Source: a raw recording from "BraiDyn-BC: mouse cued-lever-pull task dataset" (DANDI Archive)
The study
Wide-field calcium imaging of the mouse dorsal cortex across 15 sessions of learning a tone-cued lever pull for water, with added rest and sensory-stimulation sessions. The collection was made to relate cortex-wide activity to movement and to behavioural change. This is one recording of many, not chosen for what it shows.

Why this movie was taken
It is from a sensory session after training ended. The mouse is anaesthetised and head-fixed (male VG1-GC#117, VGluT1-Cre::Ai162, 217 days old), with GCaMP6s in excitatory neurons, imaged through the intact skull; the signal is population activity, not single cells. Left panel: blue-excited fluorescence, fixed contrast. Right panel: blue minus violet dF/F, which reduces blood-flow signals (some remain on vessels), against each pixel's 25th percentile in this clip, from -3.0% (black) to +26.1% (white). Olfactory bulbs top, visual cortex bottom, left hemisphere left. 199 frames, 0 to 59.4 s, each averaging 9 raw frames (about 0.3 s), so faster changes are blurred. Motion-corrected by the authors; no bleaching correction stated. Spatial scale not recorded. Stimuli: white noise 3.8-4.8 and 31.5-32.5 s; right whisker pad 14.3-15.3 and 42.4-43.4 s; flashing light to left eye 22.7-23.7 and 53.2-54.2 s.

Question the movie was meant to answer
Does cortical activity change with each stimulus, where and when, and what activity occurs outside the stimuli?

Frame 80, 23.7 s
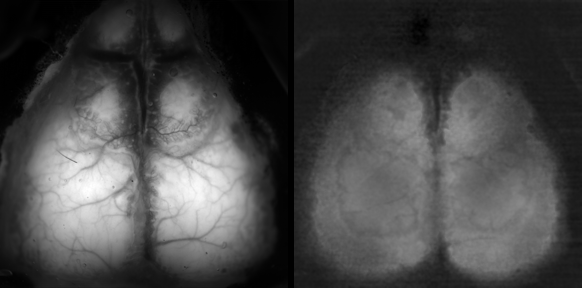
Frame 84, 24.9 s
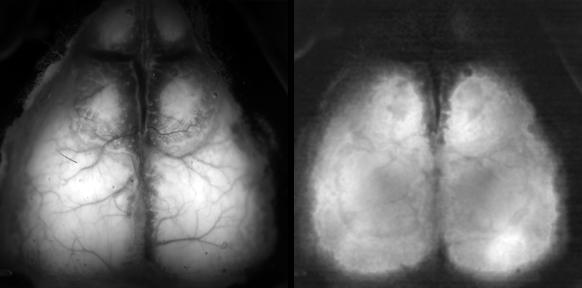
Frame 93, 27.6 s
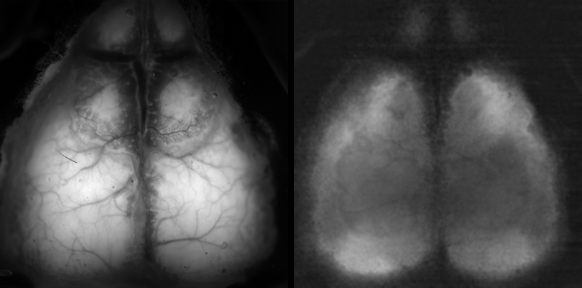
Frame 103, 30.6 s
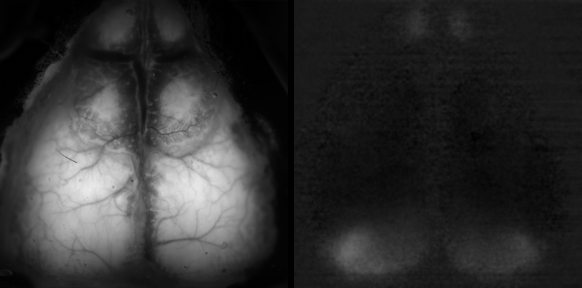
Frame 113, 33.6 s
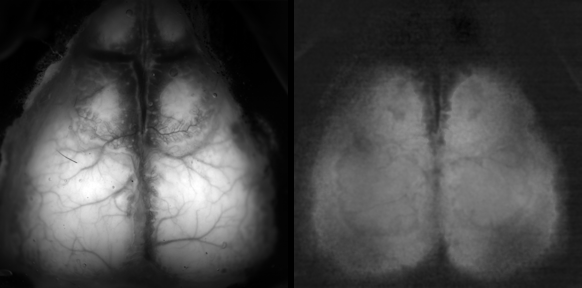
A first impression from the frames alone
The visual response keeps growing after the light is off and peaks 2-3 s after onset. Seen: right visual cortex rises within about 0.4 s of both flashes (22.8-23.1 and 53.4-53.7 s). It then grows to a maximum near 25.2-25.8 s (at the display ceiling) and 55.5 s, more than 1 s after the light ended. On the second trial the rest of cortex is silent, so a shared active state cannot carry the growth. Known: GCaMP6s is slow, but indicator decay alone does not make a signal keep rising for more than a second after input stops. Inference: the light may start a self-sustaining local active state in visual circuits, or delayed offset/thalamic rebound firing may follow it. Residual haemodynamic signal, which also lags by seconds, is the main rival explanation.

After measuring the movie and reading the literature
Visual cortex activity peaks after flicker stops
In all six flicker trials examined, from three anaesthetised mice, calcium activity in visual cortex rose quickly and then surged again, with the surge strongest about 0.6 to 1.4 seconds after the light had gone off.

What cannot be tested here comes first: no spiking, no raw violet frames and no varied flash duration, so cause and mechanism stay open. Six flashes were examined, from three mice.

Flicker to the left eye of an anaesthetised mouse excites right visual cortex within 0.2-0.4 s. In the second trial the signal then holds near 10% and rises again to 16.3%, 1.3 s after light-off, while the rest of cortex decays to baseline. The first trial has the same order but rides on a cortex-wide wave, and its corrected peak is clipped; blue, unclipped, peaks at the same time.

With indicator decay removed, late drive is greatest 1.6-2.4 s after onset in 6 of 6 flashes. Early and late maxima this high together occur in none of 117-130 flash-free windows per movie for any of the six. Pooled over the two non-discovery mice, chance is p=0.0002, or 0.0015 in a large region not drawn on the response. Noise and whisker onsets show nothing, nor do missed tones in an awake movie.

Several results weaken the idea of two separate events. Dips as deep are common in flash-free windows for several flashes (up to 81% in the second mouse), the large region tested raw gives only 1 of 6 flashes with no match, and pooled drive between peaks stays above chance. I also withdraw a general lateral origin: late onset lies lateral to the early response in 4 of 6 flashes and medial in 2.

Modelled indicator lag ends by about 1.2 s. Blood flow can inflate by only 1-3 points and blue alone keeps the late peak. Frame averaging and the baseline choice cannot delay a peak by a second. The remaining reading is neuronal: activity outlasting the light, probably a triggered slow wave or rebound, possibly fluctuating sustained firing. 'Self-sustaining' is not shown.

The source paper averages the first 2 s after onset for maps (Fig. 5e caption); passages read mention no late peak. The kind is known: awake mouse V1 has late responses at 0.4-2 s after a 50 ms flash (PMC4537103), and deep isoflurane gives a two-component response to a 1 s flash (PMC3504086). New is only the timing after a 1 s flicker under this anaesthetic. Averaging every flash of the session at full frame rate, channels separate, would decide between one event and two.

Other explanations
1. Indicator lag. Modelled kernels peak at +1.02-1.24 s and grow 0-9% after light-off; observed peaks are +1.6-2.8 s. As sole cause under 5%. Kernels were assumed, not measured here.
2. Blood flow. Violet estimated from display pixels (blue minus corrected) falls about 1-3 points, inflating the signal by at most that. Blue alone keeps the late peak (flash 2: 8.9 to 14.5%). As sole cause under 5%; small inflation likely.
3. Chance spontaneous wave. Pooled shift tests reject it as the general cause; it may contribute to main flash 1 and third-mouse flash 2. About 7%.
4. Sustained firing with fluctuation rather than a second event. Fits the above-chance trough and ordinary dip depth in several trials; main flash 2 argues against. About 25%.
5. OFF response at light-off. Late maximum is 0.6-1.4 s after it, slow for OFF firing. About 10%, as trigger only.
6. Clock error or light leak. Early onset fits the log and leak cannot outlast the light. Under 2%.
(4 and 5 overlap with the best explanation, so these do not sum to one.)

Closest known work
Nearest: PMC4537103 (opened, passages), Funayama 2015. Mouse V1, 50 ms grating flash: early response, dip, late one at 0.4-2 s (patch, LFP, VSD). Differs: awake, single flash, and no evident late LFP for flashes over 200 ms; ours is 50 ms pulses for 1 s under anaesthesia.

PMC3504086 (opened, passages): mouse V1, 1 s flash, deep isoflurane. Long-lasting second component not coupled to stimulus offset, resembling spontaneous bursts. Differs: second part starts near 130 ms; electrodes.

PMC9722264 (opened, passages): primary plus slow secondary response in slow-wave state. Differs: 10 ms flash, isoflurane, V1 wave delay 114 ms.

Left as new: only the timing after a 1 s flicker under this anaesthetic, in wide-field maps. Not opened: PMC5429040, PMC11906431, PMC13356775.

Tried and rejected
Saturation: blue panel and flash 2 are unsaturated. Motion, repeated frames and vessel-only signal: rejected (vessel 2.6%, parenchyma 3.0%). A train continuing to +4.8 s: not significant pooled. Lateral origin as a general feature: 4/6 only, dropped. Single-trial raw late peak: 5/6 exceed every flash-free window, the sixth is matched by 1.7%.

Could processing make it? 0.3 s averaging blurs but cannot delay a peak by over 1 s. The 25th-percentile baseline is a fixed offset. Violet subtraction adds at most 1-3 points. The one-minute excerpt limits the sample. Surround subtraction and decay removal are mine; the raw late peak needs neither, but the raw large-ROI test is weak. Wide-field signal sums cells and depths, so local spiking is not resolved.

Ten literature searches returned no report of this timing.

